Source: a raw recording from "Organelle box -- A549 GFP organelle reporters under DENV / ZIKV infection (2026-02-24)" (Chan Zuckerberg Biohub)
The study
Live human lung adenocarcinoma A549 cells, each well carrying one GFP-tagged organelle marker (MAP4, TOMM70, VPS35, ATG101, RAB11A or PEX3), were imaged in 3D every 6 h on a spinning-disk confocal. Conditions were two uninfected replicate wells, Dengue virus and Zika virus.

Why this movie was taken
It is one of nine Zika-well fields (well D2) with the TOMM70 marker, collected so that organelles and cell shape can be compared over time between infected and uninfected wells. Nobody chose it for what it shows. Left panel: GFP-TOMM70, mitochondrial outer membrane, maximum projection that may miss part of the cells' depth; reduced in size, gamma 0.7, fixed contrast, brightest parts may saturate. Right panel: label-free phase of the same field, one plane. No channel reports which cells are infected. There are four frames, at 0, 6, 12 and 18 h after the first; virus was added a few hours before filming, exact time and dose not given. Scale 0.352 µm per pixel. Cells can move, divide or detach unseen between frames; bleaching, drift and focus are uncorrected. Fields of one well may overlap.

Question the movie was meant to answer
In a Zika-exposed well, do the mitochondrial network and the cells' number, shape or attachment change over 18 h, and if so, how and in which cells?

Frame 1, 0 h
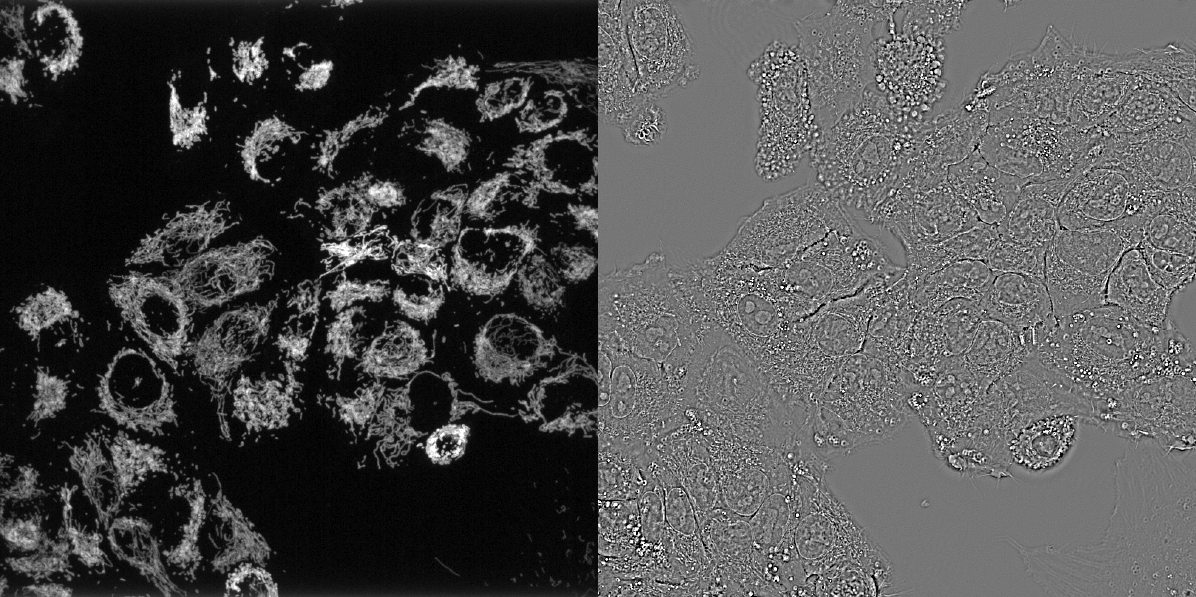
These A549 cells are lung epithelial cells growing as a flat, cohesive sheet. TOMM70, an import receptor on the mitochondrial outer membrane, outlines the mitochondria, which normally fuse, divide and travel along microtubules, so their shape reflects energy demand and stress. Zika virus replicates on remodelled ER membranes that touch mitochondria. In other work, dengue has been reported to elongate mitochondria or to fragment them (PMC12469820), Zika fragmented them in retinal epithelial cells by 48 h (PMC7381349), and Zika can cause heavy vacuolation and death. The experiment asks whether any of this develops here.

At this point, a few hours after virus addition, most cells are spread, attached and in contact, with intact nuclei and nucleoli. Their mitochondria differ from cell to cell: several cells at the sheet's left side hold long, separate tubules around the nucleus, while others pack theirs into dense crescents or patches with short loose fragments. Two cells at the upper free edge are contracted and beset with round refractile vesicles or surface blebs, with mitochondria drawn into compact clumps; the cell between them and the sheet is milder. Uninfected wells hold such cells too, so this more likely reflects retraction or loose attachment than infection. A rounded cell at the lower edge has a tight, bright perinuclear ring, although thickness adds brightness in a projection; it could be loosely attached, near division or dying. This variety is the baseline for judging later change.

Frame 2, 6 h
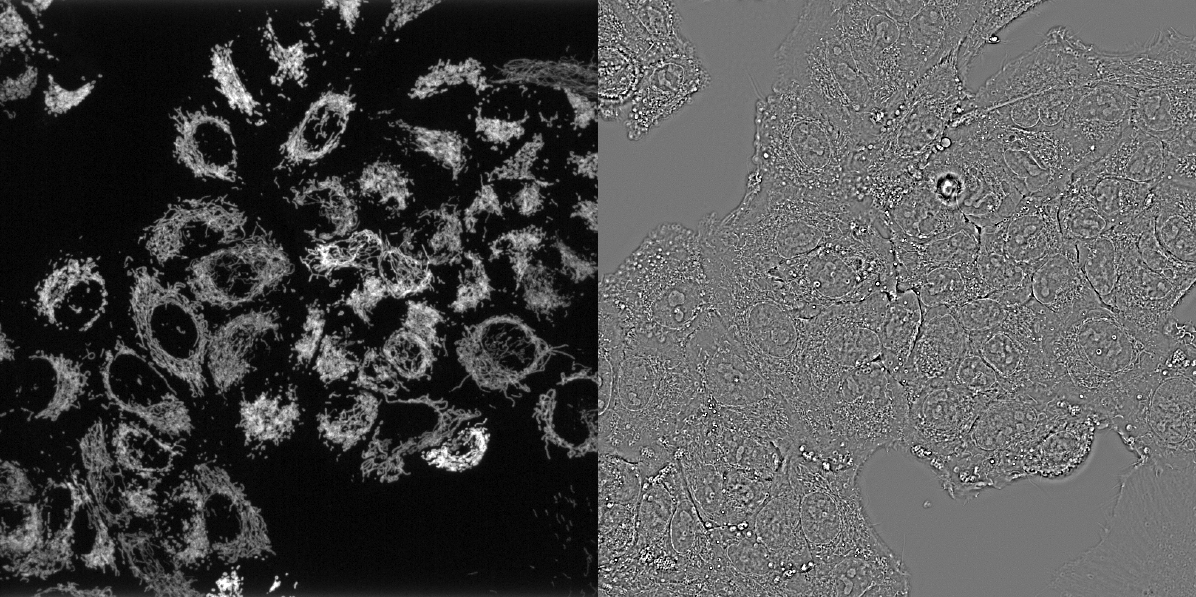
The sheet is still migrating and spreading rather than collapsing: its cells stay in contact, extend broad lamellae into free space and keep intact nuclei, and cell cover rises from about 80 to 84% of the field. At the upper edge, where the two vesicle-packed cells sat, flat cells now lie with mitochondria opened into rings around the nucleus or stretched beside it. The number of cells there is much the same and no corpses lie in their place, so the vesicle-packed cells may simply have re-spread; replacement by neighbours cannot be excluded across a 6 h gap. A round, refractile body about 10 µm wide on the sheet nearby may be a dying cell or its remnant; its origin is unseen.

The group with long tubules keeps them, and two of these cells now show clearer nuclear openings, as expected from flattening or rearrangement along microtubules. A cell at the left margin, recognisable by its two touching nucleoli, has drawn its mitochondria into a ring of short, thick pieces. They were already short when packed in a patch at 0 h, so spreading has exposed a standing difference between cells rather than revealed new fission. The lower-edge cell has broadened and joined the margin, so its rounding was not terminal. No sheet-wide mitochondrial response is evident, and the variety between cells cannot be assigned to Zika.

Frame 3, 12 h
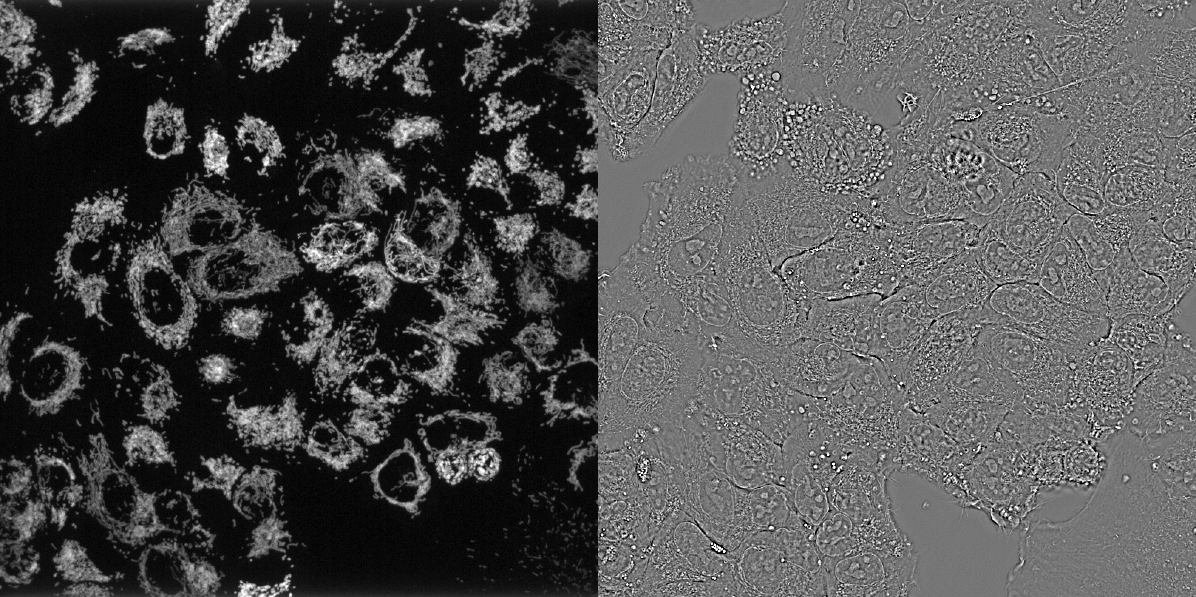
The sheet stays attached and fills most of its remaining gaps, with cell cover rising from about 84 to 95%, partly as the broad thin cell beyond the lower edge advances. At the upper edge, at least two cells are again packed with refractile vesicles or blebs, and their mitochondria are drawn into compact patches of short pieces. One vesicle-packed outline holds two mitochondrial masses, so it may be a binucleate cell or a freshly divided pair. The return of this state where flat cells lay at 6 h suggests that edge cells pass in and out of it. Zika is known to cause ER-derived vacuoles, but retraction, ordinary stress or lipid droplets could look similar.

Two neighbouring long-tubule cells keep their networks; a third has slightly shorter pieces than at 6 h, about as at 0 h. The left-margin cell with two touching nucleoli keeps its loose short pieces while moving up along the edge. Just below the long-tubule cells, two small, similar mitochondrial discs replace one tubule-rich mass, possibly daughters of an unseen division. The lower disc is gathered on a granular patch beside its nucleus. The bright lower-edge mitochondria now form two touching discs, each about 11 µm wide, in granular cytoplasm, either division or renewed stress. Near where the round body lay is a larger, granular one, about 14 µm wide, which may be the same corpse degrading or a different cell's vacuoles. Responses remain cell-specific, with no sheet-wide collapse.

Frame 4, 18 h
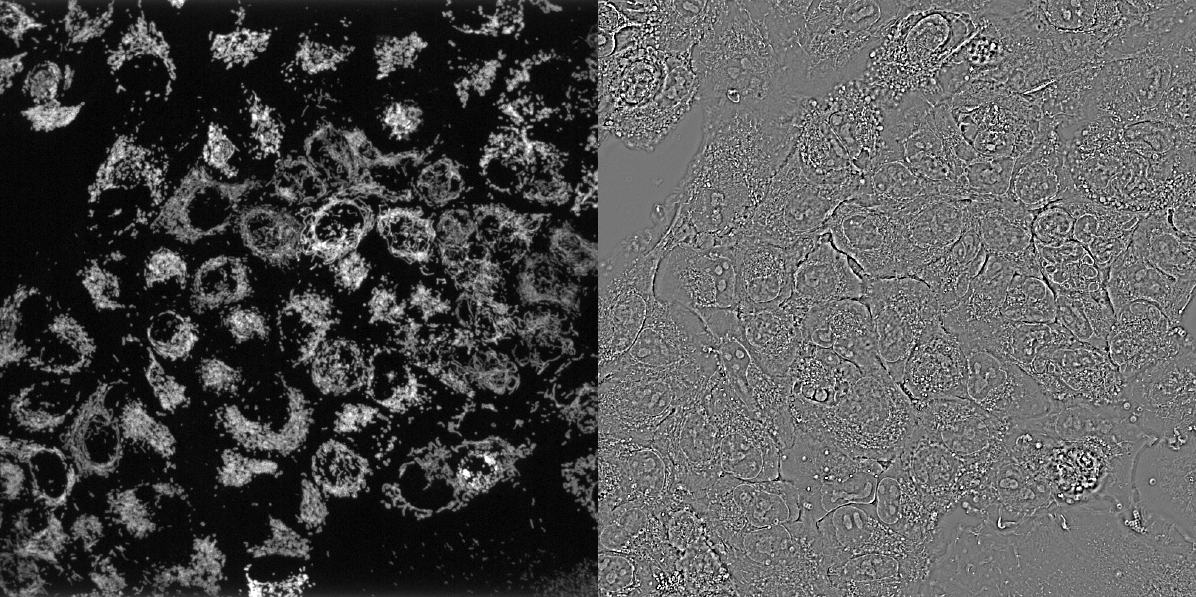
The sheet is now nearly confluent, covering about 98% of the field, and stays attached while a few cells change sharply. In the right-hand interior, a cluster beneath the upper-edge cells holds many small, rounded nuclei of unequal size, with mitochondria threaded between them; at 12 h ordinary oval nuclei lay there. Unseen faulty divisions probably produced this multinucleation. Zika disturbs mitosis in neural progenitors (PMC5180086), but A549 cells also misdivide, and an uninfected field holds a milder cluster.

At the lower edge, the bright mitochondria are reduced to a few clumps within a dark, vesicle-packed body, about 20 µm across, amid flat cells. Degeneration is likely, perhaps after a division; whether the body is a dying cell, or a corpse on or inside a neighbour, is unclear. At least two interior cells now have large vacuoles. One carries the lower of the paired mitochondrial discs, which had only a granular patch at 12 h. In Zika-infected A549 cells, replication membranes gather on one side of the nucleus, and with the related West Nile virus mitochondria condense there (PMC13288479), which would fit, but stress or engulfed debris could too.

The left long-tubule group is largely lost as such: one probable survivor keeps a network, and the others have been replaced by, or turned into, smaller cells with shorter, compact mitochondria. The bright central neighbours keep distinct long tubules. The spread cell near the upper-left edge, with its two touching nucleoli, has held loose short pieces since 0 h, so it shows no new fission. Responses diverge cell by cell; attributing them to Zika needs an infection marker.

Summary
These A549 cells form a migrating epithelial sheet. TOMM70 marks their mitochondrial outer membranes, whose shape reflects fusion, fission, transport and cell spreading. At 0 h most cells were flat and attached, with mitochondria ranging from long tubules to compact patches. Two upper-edge cells were contracted and packed with vesicles or blebs, and a lower-edge cell was rounded with a bright mitochondrial ring.

By 6 h flat cells lay where the vesicle-packed pair had been, and the rounded cell had broadened into the margin. The sheet closed its gaps, from about 80% cover at 0 h to 98% at 18 h, and a rough count by eye rose from just over 50 cells to about 70, through division and immigration, neither directly seen. Vesicle-rich cells reappeared at the upper edge at 12 h, so that state is probably reversible. The bright lower-edge mitochondria formed two discs at 12 h and were reduced to clumps in a dark, vesicle-packed body at 18 h, probably degeneration. At 18 h at least two interior cells had large vacuoles, and a cluster with many small nuclei had appeared. The left-hand long-tubule group was largely lost by then, while bright central cells kept long networks.

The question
Partly. The movie describes change but cannot assign it to Zika. The share of mitochondrial length in separate pieces shorter than about 7 µm rose from 15% at 0 h to 19% at 18 h. In three uninfected fields it went from 13–16% to about 17%, and two Zika fields ended near 20%. The small excess at 18 h shrank or vanished under some analysis settings and the Zika fields share one well, so it is a hint only; crowding, cell replacement and focus also contribute. One spread cell held short pieces at all four times, showing that such mitochondria need not be a new response. Attachment held and coverage increased, as in uninfected wells. Vesicle-packed cells also occur uninfected, so they are weak evidence of infection. Vacuolation, multinucleation and probable degeneration affected only a few cells. Infection staining and matched counts in the uninfected wells are needed.

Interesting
1. A very broad, thin cell at the lower right has visible fibres at 0 h and sparse, scattered mitochondrial pieces from 0 h on, while its edge advances into the gap. It may be senescent-like or polyploid, or simply express little GFP-TOMM70. The sparse signal is clear, its cause uncertain. DNA content, senescence markers and an independent mitochondrial dye would separate these.

2. Bright, tubule-rich neighbours recur in the sheet's centre from 0 to 18 h. They may be related cells that share reporter level and mitochondrial state, although identity across gaps is only moderately secure. Imaging every 10 minutes with nuclear tracking, plus endogenous TOMM70 staining, would test this.

3. Many small, unequal nuclei appear in an interior cluster at 18 h where oval nuclei lay at 12 h. The nuclei are clear; faulty mitosis is the likely cause but was unseen. Zika causes micronuclei and abnormal spindles in neural progenitors (PMC5180086), yet a milder cluster occurs in an uninfected field. A histone reporter, frequent imaging, a Zika reporter and counts in all wells would test a link.

4. The lower-edge cell re-spread at 6 h before probable degeneration by 18 h, so early rounding may be reversible yet precede death. Confidence is low to moderate, since a corpse taken up by or lying on a neighbour would look similar. Faster 3D imaging with a membrane label, a caspase reporter, a membrane-permeability dye and a Zika reporter would resolve its fate.

